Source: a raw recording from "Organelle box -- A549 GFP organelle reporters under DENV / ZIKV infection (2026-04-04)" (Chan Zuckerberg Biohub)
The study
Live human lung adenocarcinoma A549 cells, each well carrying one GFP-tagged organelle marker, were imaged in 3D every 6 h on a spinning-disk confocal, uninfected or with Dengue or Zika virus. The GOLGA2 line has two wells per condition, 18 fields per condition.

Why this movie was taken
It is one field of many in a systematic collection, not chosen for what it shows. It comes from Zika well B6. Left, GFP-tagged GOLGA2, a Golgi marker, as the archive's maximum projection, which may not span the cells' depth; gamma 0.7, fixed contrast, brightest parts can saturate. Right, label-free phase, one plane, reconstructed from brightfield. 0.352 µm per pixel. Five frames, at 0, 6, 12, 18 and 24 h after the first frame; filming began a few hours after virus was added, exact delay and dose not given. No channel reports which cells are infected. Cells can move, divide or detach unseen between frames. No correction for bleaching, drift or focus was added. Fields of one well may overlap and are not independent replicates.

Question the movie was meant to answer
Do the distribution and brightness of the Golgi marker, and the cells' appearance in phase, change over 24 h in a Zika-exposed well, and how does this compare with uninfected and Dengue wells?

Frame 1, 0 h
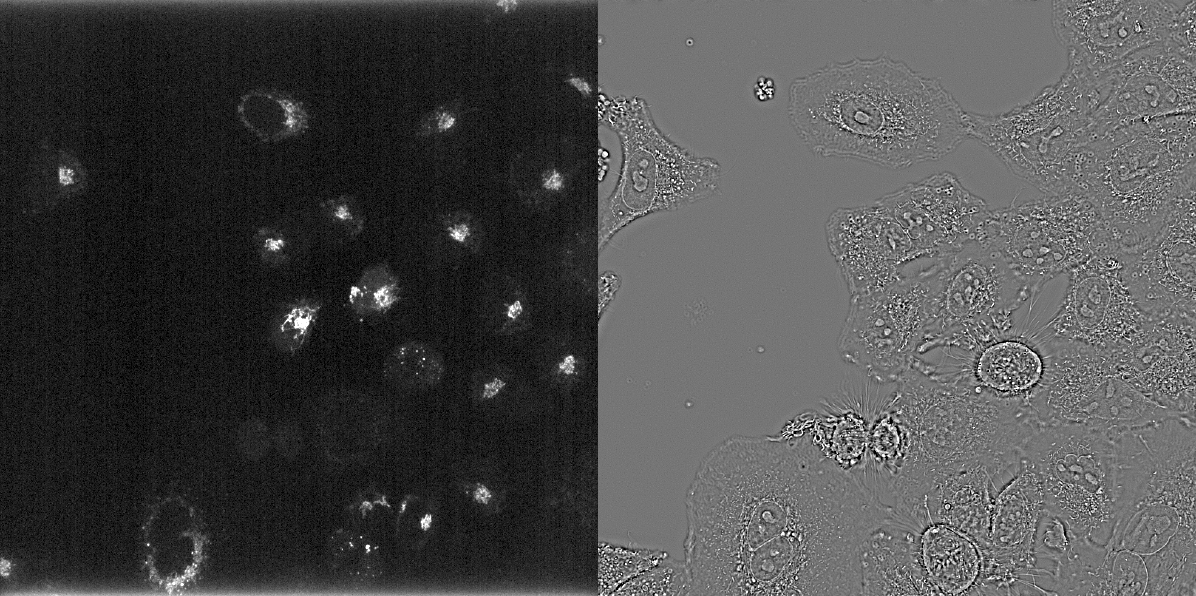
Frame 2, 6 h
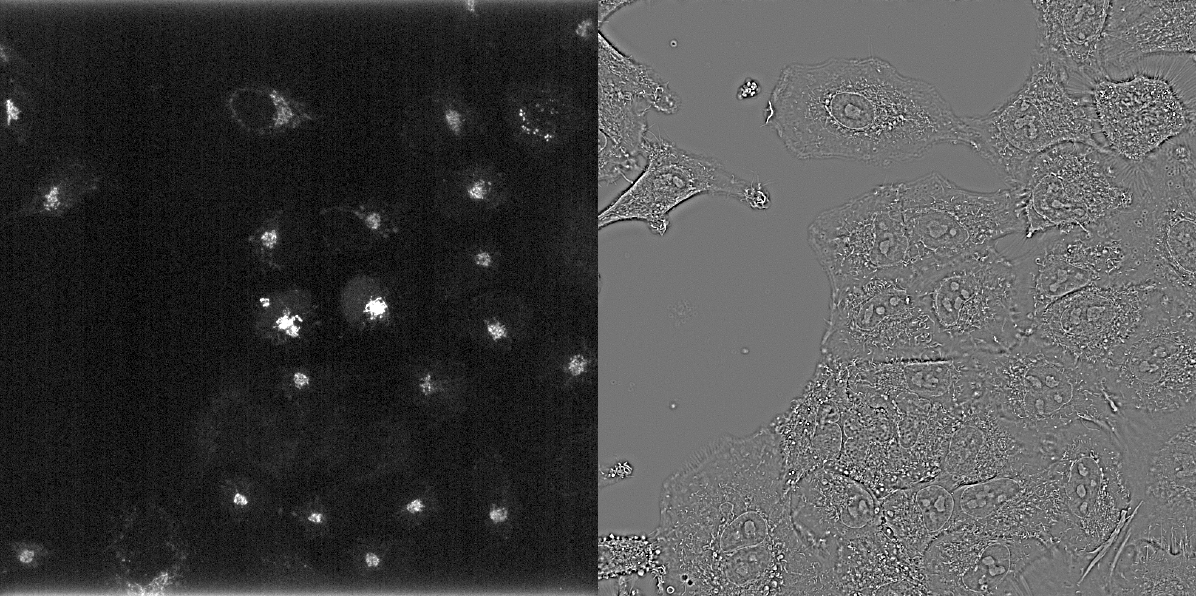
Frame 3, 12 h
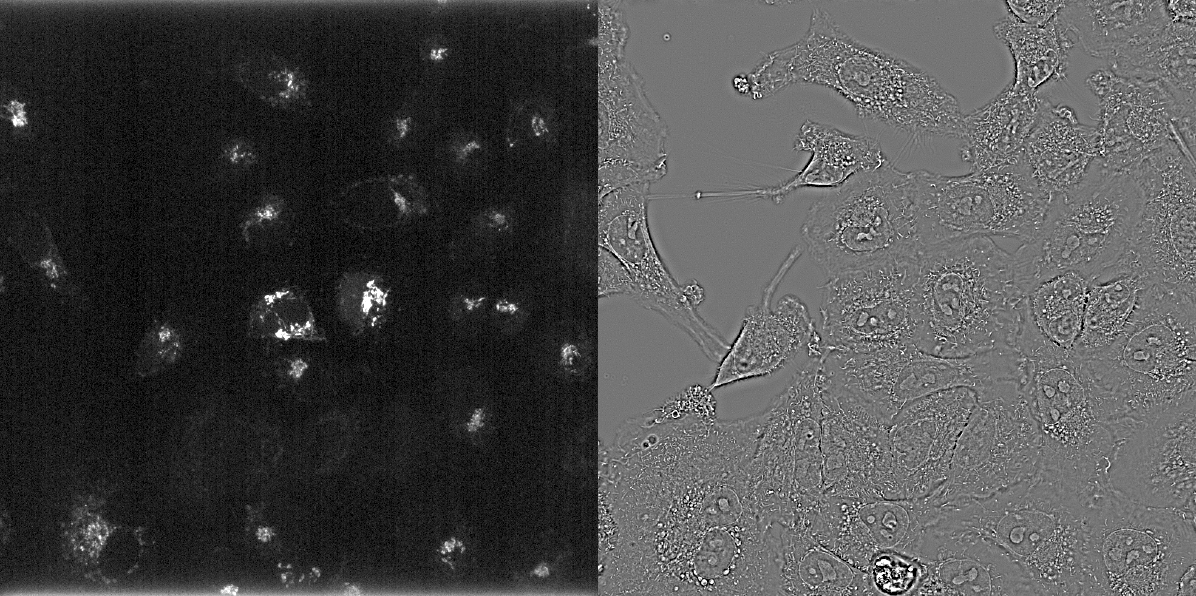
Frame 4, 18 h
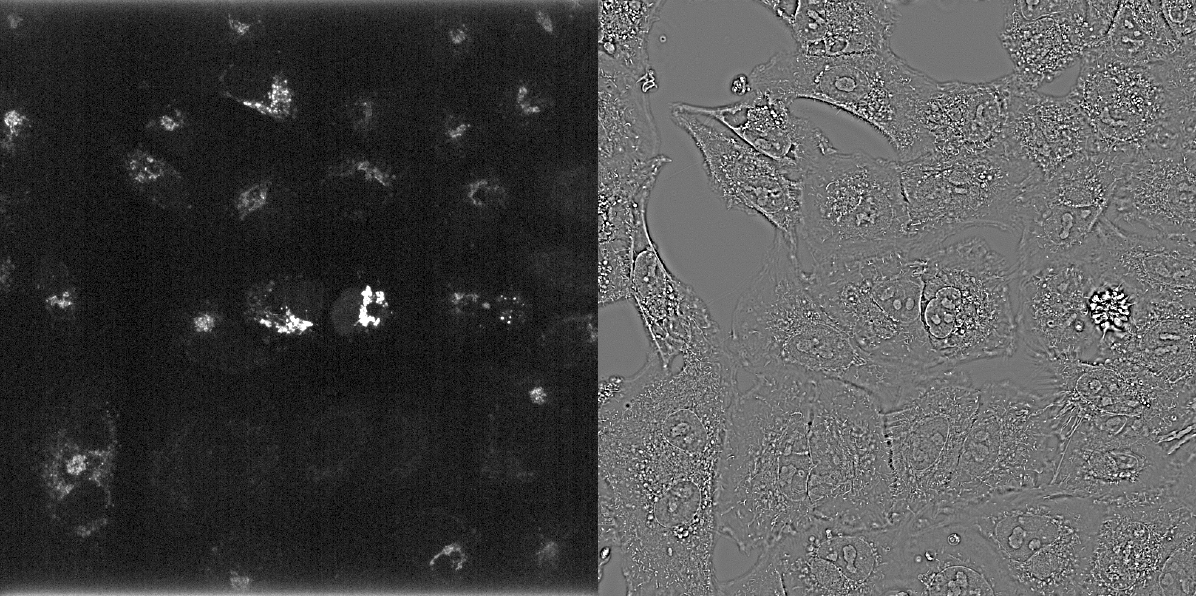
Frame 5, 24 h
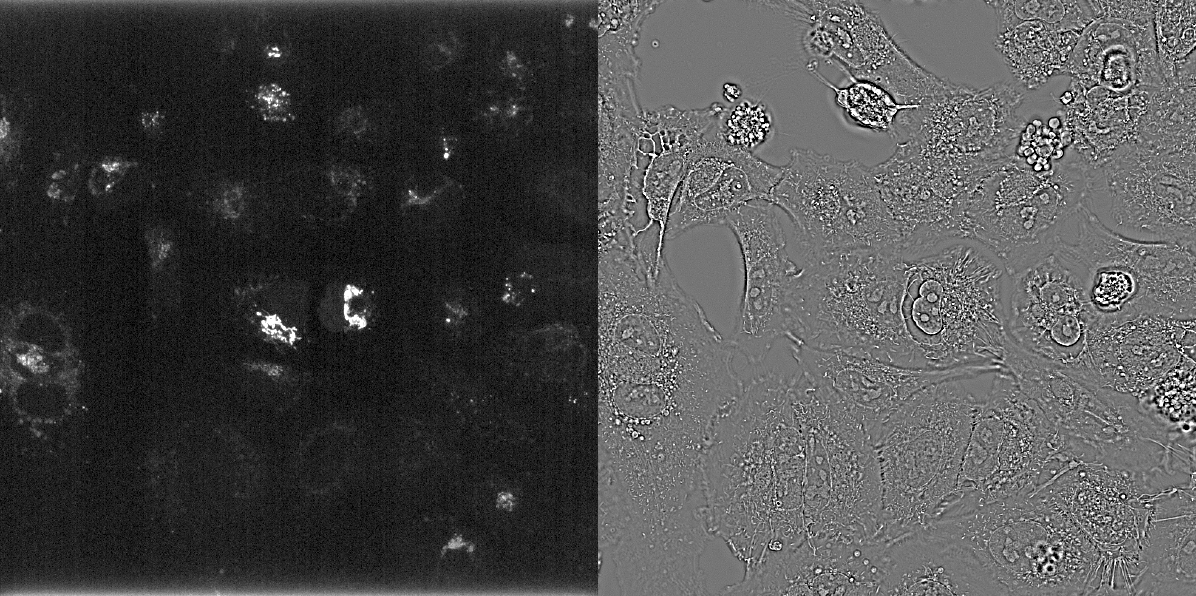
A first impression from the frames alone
A smooth zone capped by Golgi is replaced by refractile vacuoles while the Golgi arc remains. At 18 h an arc of GOLGA2 caps a smooth rounded zone pressed into the nucleus. At 24 h a cluster of refractile vacuoles lies in about the same place and the arc is still present nearby. This suggests an order: ER-like body, then vacuolation, with the Golgi displaced before it is lost. Zika is known to cause vacuolating death in some cells, but whether vacuoles arise from the juxtanuclear body is not established by this movie. It is one cell at two time points.

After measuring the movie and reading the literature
Bubbles appear beside a Golgi-capped zone, one cell
In one cell of a Zika-exposed well, a smooth round patch pressed against the nucleus under an arc of Golgi was seen at 18 hours, and six hours later a cluster of fluid-looking bubbles lay under the Golgi arc in overlapping but not identical position; nothing shows that the patch became the bubbles.

The deciding tests are missing: no infection marker, ER label, vacuole label or frame between 18 and 24 h. The two that could be run do not support conversion. No prior zone preceded 0 of 3 other clusters, that is, none of the three had one, and after drift the bubbles do not sit where the zone sat. The sequence rests on one cell.

What is seen is clear. At 12 h the cell has a compact Golgi in granular cytoplasm. At 18 h a granule-poor zone about 10 µm across lies against a straightened nuclear edge, with a GOLGA2 arc on its nuclear side and flank. Texture SD there falls from 35.6 to 22.8, against 33.8 in nearby cytoplasm. At 24 h six lumens of 1.05-1.86 µm, dark with bright walls, are clustered under the arc, which keeps most of its display signal. Dark lumens suggest fluid contents (inference).

"In about the same place" is only loosely true. Raw overlap is 76% of the cluster but 40% of the zone. The field moved about 8.5 px left between frames; corrected, the centres are about 4.6 µm apart, or about 7 µm by the nucleoli (a check and by eye). The zone may have moved, or the bubbles may have opened beside it.

The zone fits a known structure. In SNB19 cells Zika gathers ER beside a bean-shaped nucleus with Golgi around it and at its core (PMC8699624). Similar zones were judged present in 2-4 of 11 hand-picked crops from two other Zika movies and 0 of 8 control or Dengue crops, but unblinded; in the shuffled montage informal candidates included one uninfected and one Dengue cell. Golgi solidity is lower late in Zika fields, yet uninfected_5 overlaps.

Zika ER-derived vacuoles and paraptosis-like death are also known. What is left as new is only a possible order in one live A549 cell.

Imaging could contribute. Phase is one plane, so granules or vacuoles may enter or leave it; the Golgi is a maximum projection, so a wrap may be an overlap. Debris is a real rival, since refractile dead material occurs in control wells too; sharp lumens inside the granule ring argue against it here.

I put viroplasm at 65%, intracellular vacuoles at 80%, and origin from the zone at 30%. Golgi loss was never seen in this cell, so "displaced before it is lost" is untested. An ER-lumen label, LAMP1 and a fluid-phase dye every 15-30 min would decide.

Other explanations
Origin of the cluster (with about 30% for the zone itself):
1. Vacuoles from endosomes, lysosomes, macropinosomes, Golgi or ER beside the zone, about 50%. For: the cluster is offset and fills only part of the zone; a Dengue-well cell shows dark spots by its Golgi without a visible prior zone. Against: no marker either way.
2. Dead-cell debris over or inside the cell, about 15-20%. For: refractile dying or dead material occurs late, in control wells too; clusters in ZIKV_6 and ZIKV2_5 look blurred or displaced next frame. Against: here the lumens are sharp, dark-centred and inside the granule ring under the Golgi arc.
Identity of the smooth zone (with about 65% viroplasm):
3. Normal centrosomal clear area or normal variation, about 20%. For: in the shuffled montage, tiles informally noted as possible zones included one uninfected and one Dengue cell. Against: large, and straightens the nuclear edge.
4. Second nucleus or nuclear lobe, about 5%: no nucleolus; absent at 12 h.
5. Focus or projection effect, about 10%: phase is one plane, so granules or vacuoles may leave or enter focus; the Golgi image is a maximum projection, so an arc can look like a wrap. Nucleoli stay sharp in both frames, which argues against gross focus change only.

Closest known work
Nearest, opened (passages): PMC8699624. Zika viroplasm in SNB19 cells, beside a concave nucleus, GM130 Golgi around it and at its core. Same: shape, nuclear deformation, Golgi association. Differs: stained astrocytoma cells; no vacuoles in the passages read. Left as new: only the 18 to 24 h sequence in one live A549 cell, link untested.
- PMC13517270 (opened, passages): Golgi at the surface or core of the Zika compartment; no vacuole match.
- PMC10754076 (opened, passages): live Zika ER clusters converge into perinuclear compartments; no Golgi or vacuole passages matched.
- PMC6971992 (opened, passages) summarises Monel et al. 2017: ER-derived vacuoles and paraptosis-like death by time-lapse and EM. Monel itself (PMC5470047) is not in the open collection, so whether it follows vacuoles from the viroplasm is unknown to me.
- PMC7697661 and PMC7508361 (opened, passages): vacuolation in neural progenitors and myoblasts.
- PMC8648732 (opened, passages): GM130 Golgi expansion with Dengue and Zika.
- PMC7381349 (opened, no match for Golgi or vacuole).
- PMC8435300 (abstract only): viral factories of deranged ER, Golgi barely visible.

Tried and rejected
- Dark-cluster detector: mostly dying or debris clusters, in all conditions, and it missed the target cell, so its counts are not evidence of presence or absence.
- Template registration of the nucleus: r 0.33, shift (14, 8) contrary to the visible nucleoli; rejected. The field shift was used instead.
- Shuffled montage of 72 Golgi crops at 24 h (32 Zika, 24 uninfected, 16 Dengue): not formally scored. Tiles noted informally as possible zones (5, 8, 25, 34, 37, 43) were 4 Zika, 1 uninfected, 1 Dengue (key). With 32 of 72 tiles Zika this does not establish a difference.
- Golgi solidity: late pooled Zika 0.74 (n=154) versus uninfected 0.82 (n=159), none at 0 h. Against: uninfected_5 at 18 h was 0.75 with 14% below 0.65; ZIKV_6 at 24 h had only 7% below 0.65, under uninfected_5's 9%. Frames and fields are pooled, so the p value of 3e-7 is not trustworthy. It does not test the sequence.
- Prior state of other clusters: no zone seen before them.

